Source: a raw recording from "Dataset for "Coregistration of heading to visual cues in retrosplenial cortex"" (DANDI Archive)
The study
The authors image calcium activity in posterior dysgranular retrosplenial cortex of awake, head-fixed mice inside a round, air-floated chamber with visual cues on its wall. Heading relative to the wall changes when a motor turns the chamber, the mouse moves it, or the mouse is turned. They ask how this cortex aligns the sense of heading with visual landmarks.

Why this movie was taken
It is one of many recordings, here with the mouse (female SKKS124, Slc17a7-Cre; TITL-GCaMP6s) moving the chamber freely with its paws. There is one grey panel: two-photon fluorescence of GCaMP6s in excitatory neurons, brighter when calcium rises with firing. Pixels are 1.09 µm (field about 520 µm). The excerpt lasts 59.6 s: 150 frames 0.4 s apart, each averaging 4 raw frames, timed at 10 raw frames/s as in the paper (the file states about 20). Averaging hides faster changes. Sideways motion was corrected; focus shifts and bleaching were not. Contrast is fixed; the picture may be rotated or mirrored. No stimulus times are given. Floor speed (3 s means) was 3-56 mm/s, lowest at about 30-36 s and 57-60 s. Heading was sampled at about 101-125° from 27 to 36 s and 308-316° from 54 s; cue positions were not recorded. The clip was not chosen for its content and may be uneventful.

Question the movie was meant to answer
Does the activity of individual neurons vary with the mouse's heading or movement in the chamber, and if so, how?

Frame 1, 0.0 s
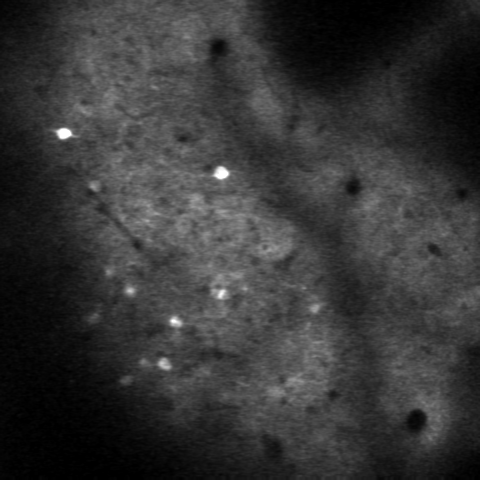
This is a patch of awake mouse retrosplenial cortex in which excitatory neurons carry GCaMP6s, set in a dense felt of their dendrites and axons, the neuropil. Spikes open voltage-gated calcium channels, calcium binds the sensor, and fluorescence rises within a few hundred milliseconds and fades over a second or more, so each soma reports a smoothed version of its recent firing. In other work, retrosplenial neurons combine visual input with head-direction signals from the anterior thalamus, and some fire only at particular headings or near particular landmarks. The experiment asks whether individual cells here brighten as the mouse turns the chamber with its paws or faces a given direction.

At the start, most of the population appears quiet: the neuropil glows diffusely, and many somata are only faint rings or dark spots against it, as expected when calcium is low and the sensor is kept out of the nucleus. About ten cells stand out. Two are saturated and filled throughout, one with short processes showing; they may be firing strongly, but constant brightness would suggest sensor overload or poor health instead. Blood vessels, which lack sensor and absorb light, probably make the round holes, the thin dark line and the broad shadowed bands.

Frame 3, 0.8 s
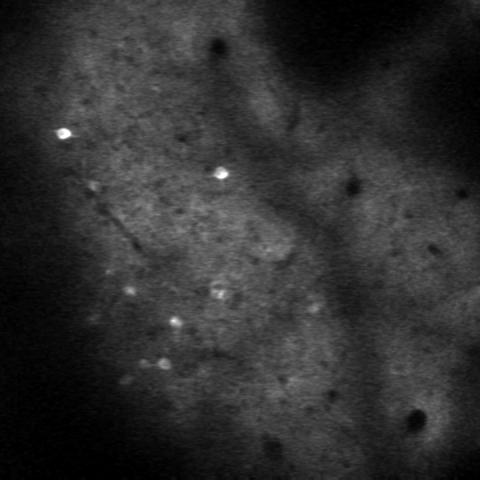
Most of this patch dims over 0.8 s, but not evenly. The neuropil and the edge cell lose about a tenth of their brightness, while the second very bright cell, the bright spot beside the mid-field ring-like soma and the lower soma of the lower pair lose about a fifth to a quarter. A shared drop in input, perhaps with arousal or paw movement, could lower calcium everywhere, and in a few cells firing may also be easing, since GCaMP6s could begin to fade this fast. The tissue has probably also shifted slightly in depth: a ring-like soma in the bright neuropil patch blurs away, a short stretch of the thin vessel comes into view at its lower end, and a fine dark line in the upper neuropil is lost. Brain movement as the mouse pushes the chamber could do this.

The two brightest cells become less clipped without leaving saturation. Because tissue around them dims too, this does not separate strong firing from sensor overload. Nothing here can yet be tied to heading.

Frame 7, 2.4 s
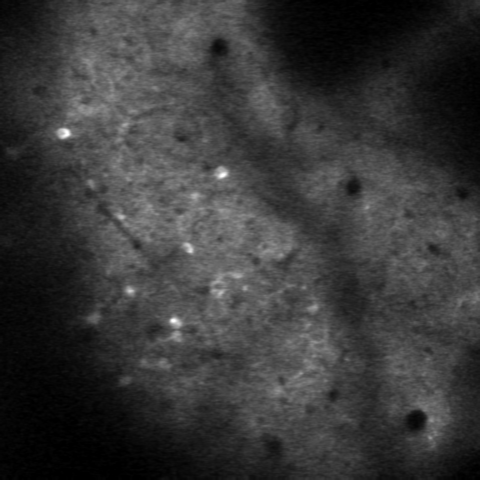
One neuron in the mid-field neuropil probably fires a burst near the end of this interval. Its soma is a faint crescent at 1.6-2.0 s and more than three times as bright above its surroundings at 2.4 s, which fits GCaMP6s reporting a rapid calcium rise in cytoplasm around a dimmer nucleus. The thin vessel nearby stays sharp, so a depth shift alone is a weaker explanation for this cell.

Other changes are slower and less certain. A soma beside that vessel and another near the second very bright cell emerge from about 1.6 s, and the lower soma of the lower pair keeps fading although the neuropil around it has recovered, as expected if its calcium is being cleared. Depth is still moving: the fine dark line in the upper neuropil returns, and fine processes, probably dendrites or axons, sharpen in the lower neuropil. The two brightest cells dim further, and the one at the edge now shows a clearer dark centre, making nuclear filling by sensor overload less likely. The mouse is pushing slowly and heading was sampled only at 146° and 160°, so tuning remains untested.

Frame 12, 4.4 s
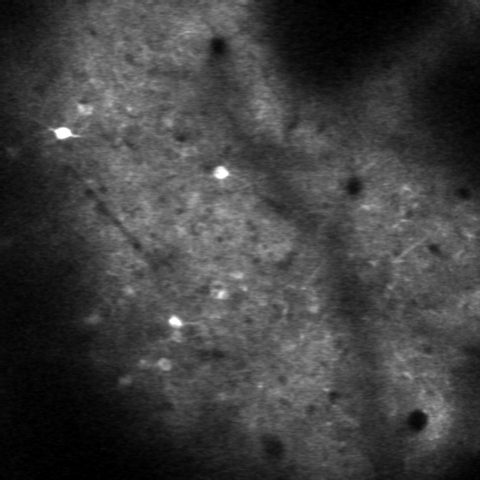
The neuron at the edge of the neuropil probably fires a strong burst just before 4.4 s. It fades to a dim-centred ring by about 3.6 s, recovers slightly at 4.0 s, then saturates within 0.4 s as thin processes appear on both sides, as if calcium rises in soma and proximal dendrites together. The thin vessel nearby stays sharp across that jump, so refocusing alone is a weaker explanation. This rise and fall argues further against fixed sensor overload.

The second very bright cell and the upper soma of the lower pair brighten more gradually from about 3.2-3.6 s, while the lower soma of that pair begins to recover only around 4.0-4.4 s, so activity looks staggered between cells. The mid-field neuron that flared at 2.4 s fades over about 1.2 s, fitting GCaMP6s decay after a brief burst.

Fine processes appear and vanish in the lower and far neuropil, from depth drift, dendritic calcium or both. Mean speed rises from 15 mm/s before 3 s to 41 mm/s after it, and the sampled heading swings from 118° to 284°, so movement, heading and arousal could all contribute to the shared rise.

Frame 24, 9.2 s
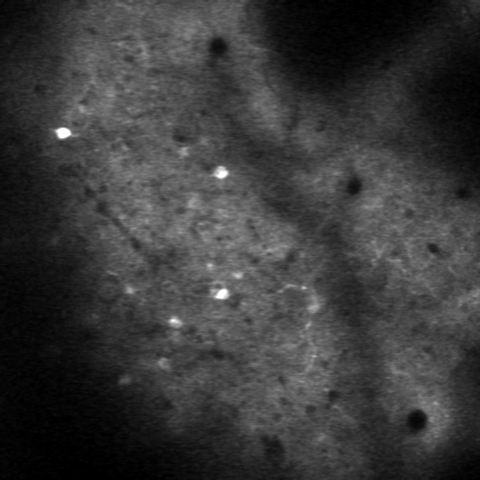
Several neurons probably fire in a staggered order rather than as one block. A soma between the two brightest cells flares by 5.2 s, then fades from 6.8 s over about two to three seconds, as expected when calcium and GCaMP6s decay after a burst. The second very bright cell peaks at 6.0-6.4 s, when branches beside and below its soma light up, possibly because back-propagating spikes admit calcium into its dendrites. The lower soma of the lower pair also completes a slower rise, peaking at about 5.6-6.4 s. By 9.2 s the second cell's branches are gone and interior shading has returned, which supports real activity over sensor overload.

As these cells and the surrounding neuropil dim, a ring-like soma in the lower mid-field instead grows brighter on one side, jumping near 7.6 s, and its small neighbour peaks at about 8.0 s. Opposite changes argue against a single focus shift, and the thin vessel stays visible. A beaded process appears at 9.2 s, from activity or depth drift.

Staggering would suit cells with different preferred headings, but the mouse also slows, from a mean of 41 mm/s at 3-6 s to 16 mm/s at 6-9 s, so changing movement could equally produce it.

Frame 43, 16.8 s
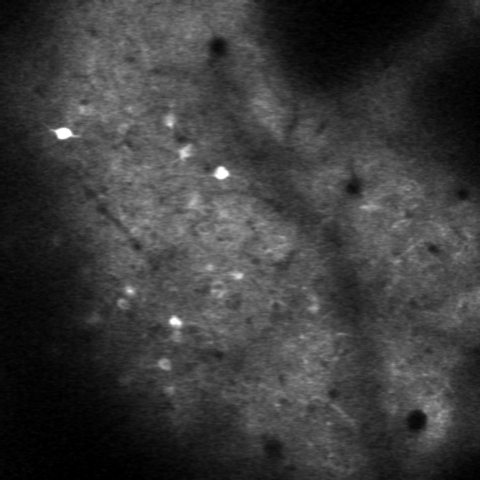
Activity passes to different neurons while a few cells stay high. The bright side of the ring-like soma in the lower mid-field fades stepwise, partly by 12.8 s and to a dim ring by about 16 s, as calcium clears after its earlier activity. Its small neighbour is nearly absent from 10.4 to 12.8 s, then returns and peaks near 15.6 s with short processes showing, probably a separate burst.

A neuron beside the lower part of the thin vessel flares between 12.0 and 13.2 s and fades over the next few seconds, fitting a brief burst and GCaMP6s decay. Both somata of the lower pair rise with it. The second very bright cell stays saturated from about 9.6 s, suggesting repeated or sustained firing, although clipping hides its modulation.

Several upper somata join late: two near the edge cell at about 15.2-15.6 s, one beyond the second bright cell from 15.2 s, and the soma between the two brightest cells at 16.8 s. The beaded process shows its fullest branching at 12.8 s and is lost by 14.4 s; dendritic calcium or a depth shift could explain this.

The mouse pushes fairly steadily here (37-43 mm/s) while the heading changes widely, so shifting heading or other inputs could be handing activity between cells, but each heading is passed too briefly to test that.

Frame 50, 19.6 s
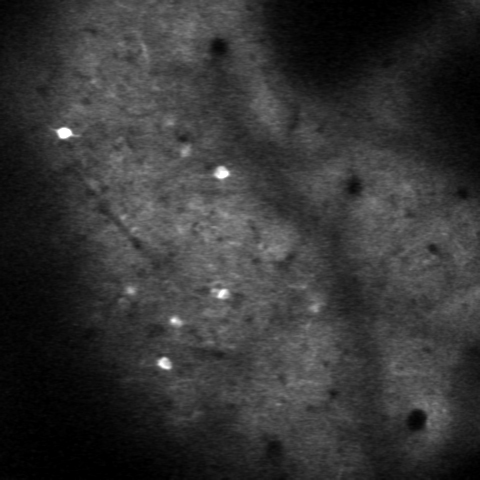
Activity shifts between neighbouring neurons again. The lower soma of the lower pair goes from a dim ring at 16.8 s to saturation by 18.0-18.4 s, as calcium probably builds over several spikes, then regains some interior shading. Its upper partner stays bright through that rise and only fades from 18.4 s, so the two peaks overlap rather than exchange. The ring-like mid-field soma brightens again on one side, and stays bright, while its small neighbour disappears by 18.4 s. The bright side may be a second cell touching the ring. These opposite changes favour cell-specific firing over a shared focus shift.

A thin process beside a soma near the broad shadowed band lights up by 18.4 s, with a beaded process below, then fades in place over about 1.2 s. It occupies the place of the beaded process seen at 9.2 and 12.8 s, so it is probably the same neurite. That decay suits a brief dendritic or axonal calcium transient, though a passing depth shift remains possible. Another process, in the upper neuropil, appears at 17.2-17.6 s and fades more slowly.

Two upper somata fade after 17.6-18.0 s and the neuropil dims by about a tenth after 18.4 s, as mean speed falls from 43 to 21 mm/s, perhaps as shared drive falls. The two brightest cells stay high, so their activity outlasts these bursts.

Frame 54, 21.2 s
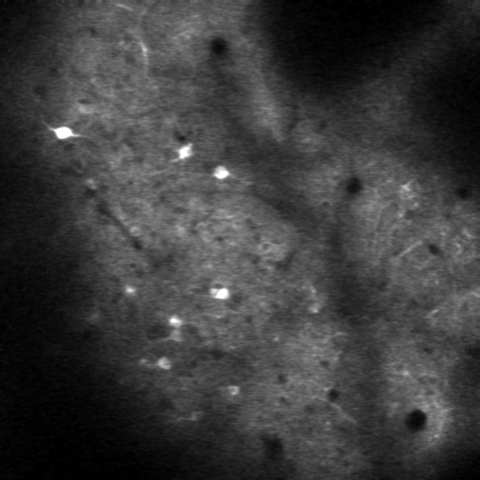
Activity swings back toward the upper neurons after a short lull. The soma between the two brightest cells, which flared near 5 s, stays faint until 20.4 s, brightens at 20.8 s and saturates with short processes at 21.2 s, probably a new burst with calcium rising in its proximal dendrites. Processes on both sides of the edge cell lengthen in step, so this cell may also be firing more, although its clipped soma cannot show it.

The lower soma of the lower pair fades as calcium clears, while its upper partner brightens and the ring-like mid-field soma fills out. A ring-shaped soma farther below also emerges at 20.8 s.

Fine processes then appear across the far and upper neuropil, mostly at 21.2 s. Shared drive during movement or arousal could raise dendritic and axonal calcium this broadly, but small vessel profiles sharpen too, so a depth shift probably contributes. The opposite changes among somata still favour some cell-specific firing; their link to heading remains untested.

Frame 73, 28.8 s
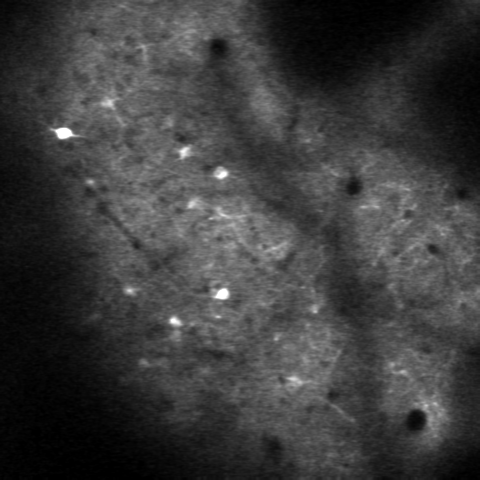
Activity is passed on again, with several neurons probably bursting in turn as others go quiet. The soma between the two brightest cells fades from its 21.2 s burst, is faint at 24.8 s, then jumps back with short processes at 28.0 s and is already declining by 28.8 s. The second very bright cell holds until about 26.0 s, then dims and regains interior shading. A soma near the edge cell flares at about 24.8-25.2 s, a soma below the second bright cell rises through 24.8-25.6 s, and one above it flares at 25.2-25.6 s with a thin process running up from it and is nearly lost by 28.8 s. An upper neuron with a thin process emerges at 28.8 s.

The ring-like mid-field soma fades while its bright side saturates again from 28.4 s, strengthening the case for touching cells.

At 24.4-24.8 s the edge cell shrinks and loses its processes, then soon regains them. Focus probably shifted, so appearing processes are weaker evidence of dendritic calcium than I suggested earlier.

From 27 s heading stays near 101-125°, yet some cells fall while others rise, so heading alone is unlikely to explain every change.

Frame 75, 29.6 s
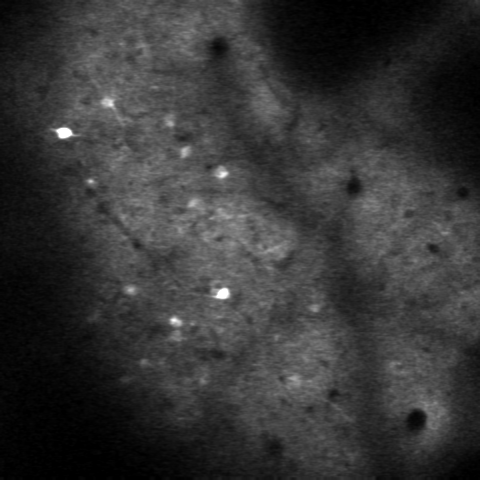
The imaged plane has probably shifted in depth again, while shared activity may also be falling. Over 0.8 s the neuropil dims across the patch and fine processes in the far and lower neuropil blur away, fading partly by 29.2 s and mostly by 29.6 s. Calcium clearing from dendrites and axons could contribute, but part of the thin vessel also loses contrast, and a faint ring-like soma replaces bright processes beyond the broad shadowed band, which suits a different depth better.

The soma between the two brightest cells dims and loses its short processes, so its recovery at 28.8 s may have been partly focus rather than a new burst. The upper neuron with a thin process holds its brightness and looks rounder, and another upper soma emerges by 29.6 s; either could be firing or coming into focus. The bright cell touching the ring stays saturated, consistent with sustained high calcium.

Heading remains within the same narrow range, so these changes are poor evidence for directional tuning.

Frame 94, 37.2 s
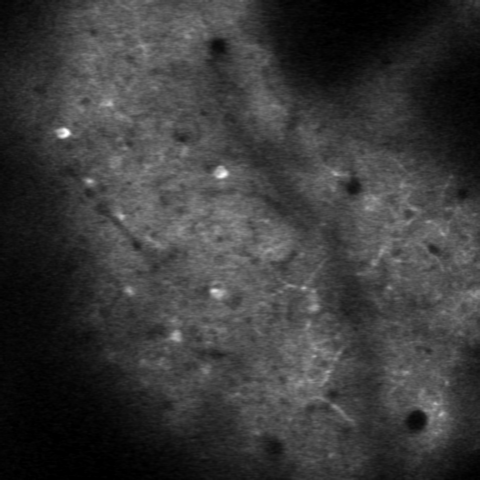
Several neurons lose signal during the mouse's slow period (means of 3 and 6 mm/s from 30 to 36 s), then recover in sequence, so locomotion or arousal may modulate part of this population. The second very bright cell loses most of its signal by 32.0 s, matches the neuropil from 33.6 to 36.8 s, and jumps back within 0.4 s at 37.2 s. Its steep loss at nearly constant heading suggests that heading alone does not set its rate. The edge cell holds high calcium longer, dims to 34.8 s and saturates again at 35.6 s, while the mouse is still slow. A small soma just beneath the upper soma of the lower pair peaks at about the same time; it is a third cell, and the pair's original lower soma stays dark.

Slowing does not silence every cell. The bright cell touching the ring stays high to about 32 s and then declines, while a soma wedged against it more than doubles its brightness and is the brighter of the two from about 33 s. A soma at the thin vessel's upper end also brightens around 32-33.6 s and stays up.

Small vessel and nuclear profiles well away from these cells change their pattern from about 30 s, so the imaged depth probably moved as pushing stopped. Depth shifts of several micrometres occur in behaving mice, although somata are less affected by them than small processes (PMC7318612). Part of the apparent swap and silencing could therefore be refocusing, and one slow spell cannot separate these.

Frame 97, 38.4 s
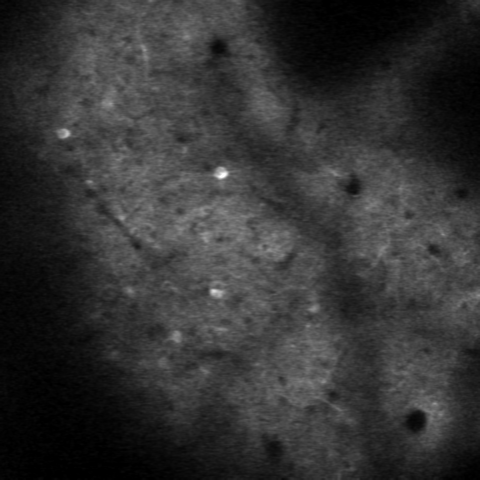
Shared activity across this patch probably eases after its rebound, while one neuron keeps calcium high. Processes in the far neuropil strengthen slightly at 37.6 s, then fade along with the surrounding neuropil by 38.4 s. The branched process beside the shadowed-band soma nearly disappears, though its soma remains visible. Calcium clearing from dendrites or axons could take about this long, but a fine process emerges in the upper neuropil at 38.4 s and the thin vessel becomes crisper, so a depth shift probably removes some processes from view.

The edge cell loses its saturated fill and shows a dimmer centre again, and the small soma beneath the already dim upper soma of the lower pair fades, as expected if firing slows and GCaMP6s decays. The second very bright cell stays near saturation. The bright spot beside the ring is now the wedged soma, which holds roughly steady, while the touching cell that was bright before 32 s has sunk toward the neuropil. The second cell's persistence suggests cell-specific drive. Speed is recovering only slowly (mean 17 mm/s) and heading was sampled at 18° here, having left the narrow 101-125° range, so neither factor can be isolated.

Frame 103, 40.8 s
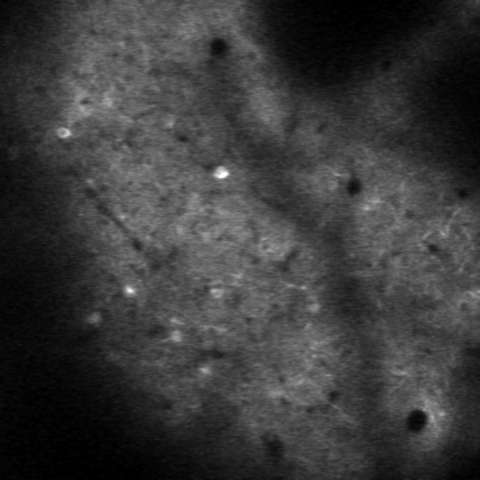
Activity probably passes from one lower mid-field neuron to another. The soma wedged between the ring and its bright neighbour, which had outlasted the earlier dimming, loses signal from about 39.2 s and is only a dim ring by 40.8 s, as expected if firing slows and calcium clears; the bright neighbour itself stays dark. A soma beyond the lower end of the thin vessel rises over the same period, from barely visible at 39.2 s to near saturation by 40.8 s. Its stepwise climb over more than a second suggests calcium building over several spikes. The vessel stays visible and the second very bright cell stays near saturation, so a single refocusing step explains this exchange poorly, although the wedged soma's visibility may also depend on depth.

Fine processes appear in the lower neuropil at 40.0 s, together with a soma near the shaded margin, and in the far neuropil mainly at 40.8 s. Returning shared drive could raise dendritic or axonal calcium, but the upper process strengthens at 39.2-39.6 s and then weakens, so depth drift probably contributes. The edge cell keeps its dim centre, so it does not join this rise. Mean speed has climbed to 39 mm/s while heading stays near 345-350°, so renewed movement is a plausible driver.

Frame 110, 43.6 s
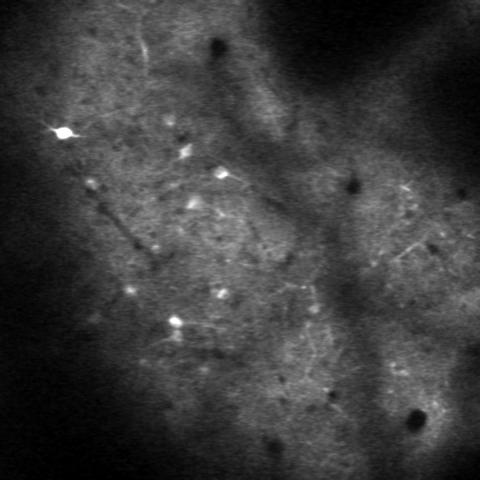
Several neurons probably join a new round of firing, each on its own time course, as the mouse reaches its fastest pushing (mean 56 mm/s from 42 s). The edge cell rises from a dim-centred ring at 41.2 s to saturation with processes on both sides by 42.0-42.4 s and stays there, suggesting a sustained burst. By 41.6 s the upper soma of the lower pair brightens strongly, and the bright cell touching the ring, dark since about 35 s, jumps back to saturation while the wedged soma beside it stays dim, reversing the pair's balance. An upper soma also flares at 41.6 s and is fading by 43.2 s, while one below the second very bright cell builds to about 43.2 s and another, between the two brightest cells, appears only at 43.6 s.

The soma beyond the thin vessel's lower end dims to 42.8 s as calcium clears. That opposite change, with the vessel still visible, argues against refocusing alone. Fine processes in the upper and far neuropil appear by 42.8 s, from dendritic or axonal calcium, depth drift or both. Heading also swings from 350° through 257° to 91°, so the staggering could reflect changing direction as well as movement.

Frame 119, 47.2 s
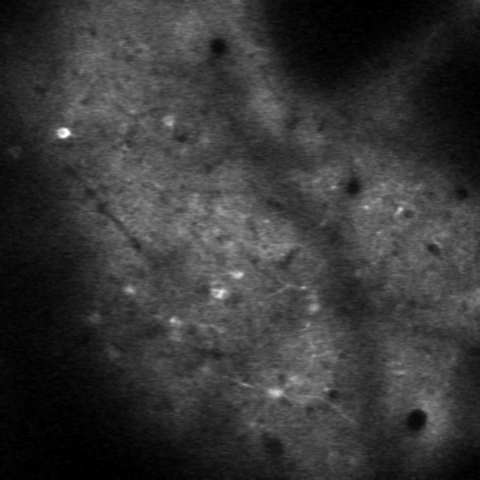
Activity probably drains from the upper neurons while lower ones take over. The second very bright cell fades from 44.0 s and matches the neuropil by about 46.0 s, and the somata on either side of it are lost over the same period. The upper soma of the lower pair also dims, fitting slower firing and GCaMP6s decay. The edge cell stays saturated to 46.4 s before its dimmer centre returns.

Meanwhile a neuron in the lower neuropil brightens from about 44.8 s, peaks near 46.0-46.4 s with long processes and begins to fade, as if a burst raised calcium in its soma and dendrites. The ring cell's small neighbour joins at 46.0-46.4 s. The thin vessel stays visible, so refocusing alone is a poor explanation, though far-neuropil processes that peak at 44.8 s and vanish by 45.6 s may partly reflect depth drift.

The second bright cell now falls silent while the mouse is still pushing well (means of 56 mm/s before 45 s and 31 mm/s after it), which weakens my suggestion that slowing silenced it. Heading was sampled at 153° and 286° here; it had been bright near 153° before (146° and 160° at the start), so one direction does not explain the loss either.

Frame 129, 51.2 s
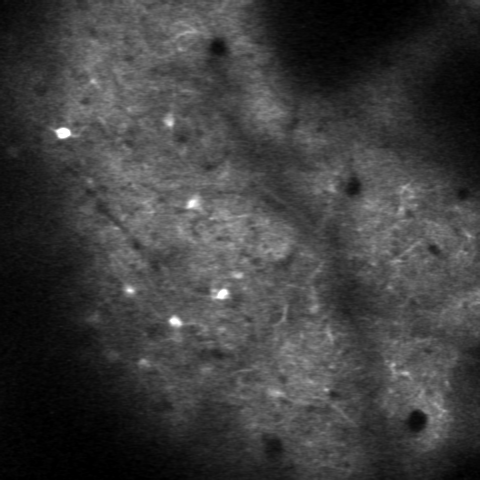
A quiet phase probably gives way to a new round of firing in several neurons. The edge cell loses signal through 49.2-50.0 s, then saturates with processes on both sides by 50.8-51.2 s. A neuron between the thin vessel and the broad shadowed band, the one just below the second bright cell, emerges from the neuropil at 50.4 s and is very bright 0.8 s later. The bright cell touching the ring starts up at about the same time, and the upper soma of the lower pair and the soma beyond the vessel's lower end follow sharply by 51.2 s. Calcium building over a run of spikes would fit these rises. The ring cell's small neighbour dims at 50.8-51.2 s instead, and the second very bright cell stays dark throughout, so firing looks cell-specific.

Focus also moves. Near the shadowed-band soma, a branched process gives way to an oblique one at 48.0-48.4 s, then returns by 49.2 s; such swapping suits alternating depths. The fine processes spreading through the upper and far neuropil at 51.2 s therefore need not mean dendritic calcium alone.

The mouse is moving briskly (mean 49 mm/s from 48 to 51 s) in both the quiet phase and the recovery, so speed alone does not explain the lull. Heading turns from 240° to 51° across the recovery, and arousal was not measured.

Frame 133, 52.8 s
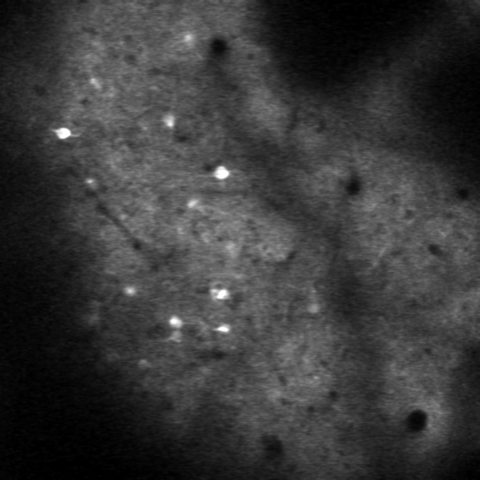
The second very bright cell probably ends its silence with a strong burst. Absent from the neuropil at 51.2 s, its soma is faint at 51.6 s, saturated by 52.0 s and still full at 52.8 s, as if spikes load it with calcium faster than it can be cleared. Its rise begins while far-neuropil processes are still visible, and at 40.8 s it was near saturation with such processes in view, so refocusing alone is a weak explanation. The mouse is slowing as this happens, from a mean of 49 mm/s to 12 mm/s, so the cell had been dark during brisk pushing and bursts as pushing eases, the opposite of what a simple speed signal would do.

A soma below the ring cell follows, faint at 52.4 s and bright by 52.8 s, and the small soma beneath the upper soma of the lower pair emerges more gradually. The neuron that had just flared below the second bright cell is already fading, while the edge cell stays saturated, so firing again looks staggered.

Most fine processes fade between 51.6 and 52.8 s. Dendritic or axonal calcium may be clearing, but the thin vessel sharpens and a dark line appears below the second bright cell, so depth probably shifts too. Heading turns from 51° to 329° meanwhile.

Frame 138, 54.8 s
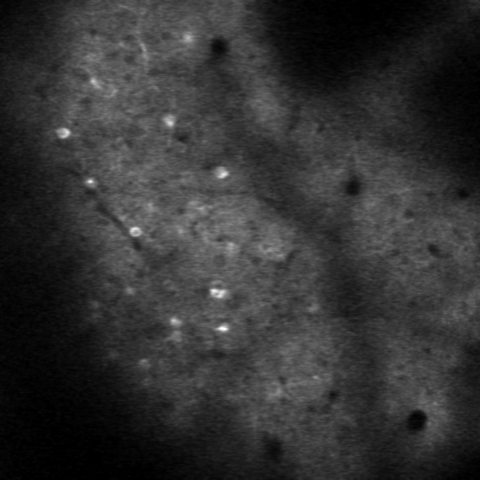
A neuron beside the lower part of the thin vessel probably fires a burst while several recently active cells wind down. Its soma is a barely visible ring at 54.0 s, a bright one at 54.4 s and slightly dimmer by 54.8 s, with a dark centre that fits calcium rising in sensor-filled cytoplasm around a sensor-poor nucleus. The adjacent vessel is visible before and after the jump, so refocusing alone explains it poorly.

Over the same two seconds the edge cell loses its processes and the second very bright cell its saturation, and both show dimmer interiors again. The upper soma of the lower pair and the one beyond the vessel's lower end also fade, as expected when firing slows and GCaMP6s decays. A process in the upper neuropil strengthens to 54.4 s, from dendritic or axonal calcium or a depth shift.

Heading is 308-316° from 54 s, so the burst coincides with that direction. The same neuron's only other strong flare, peaking at 13.2 s, followed a heading sample of 309° at 12.0 s, and headings of 279-286° and 329° sampled a few seconds ago did not raise it. Two coincidences with coarsely sampled heading make it a candidate for directional tuning, no more.

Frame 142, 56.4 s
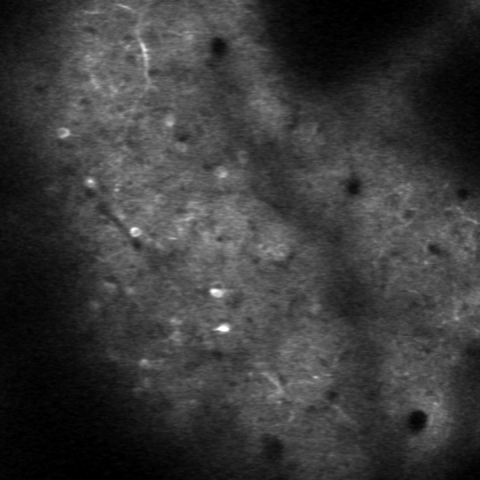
The upper neurons keep winding down while two lower mid-field neurons probably fire more, all with heading held near 309°. The second very bright cell dims stepwise to a weak soma by 56.4 s, as expected when firing slows and calcium is cleared over one to two seconds. The edge cell declines to a dim-centred ring, and the soma above the second cell fades too. In contrast, the soma below the ring cell brightens by 56.0 s with a short process, and the soma wedged against the ring fills in as its touching neighbour fades, repeating the swap of 33-37 s. The neuron beside the lower vessel stays high after its rise, suggesting continued spiking or slow GCaMP6s decay.

Fine processes emerge from 56.0 s in the lower and far neuropil, and the upper one brightens sharply at 56.0-56.4 s. Dendritic or axonal calcium could do this, but faint ring-like somata appear alongside them, and small vessel and nuclear profiles away from the active cells now resemble those of the earlier slow spell more than the intervening seconds, so the same tissue depth has probably returned. That makes the repeated swap weaker evidence of firing. The soma below the ring and the second cell still move oppositely at nearly constant heading, so direction alone is unlikely to set their signals.

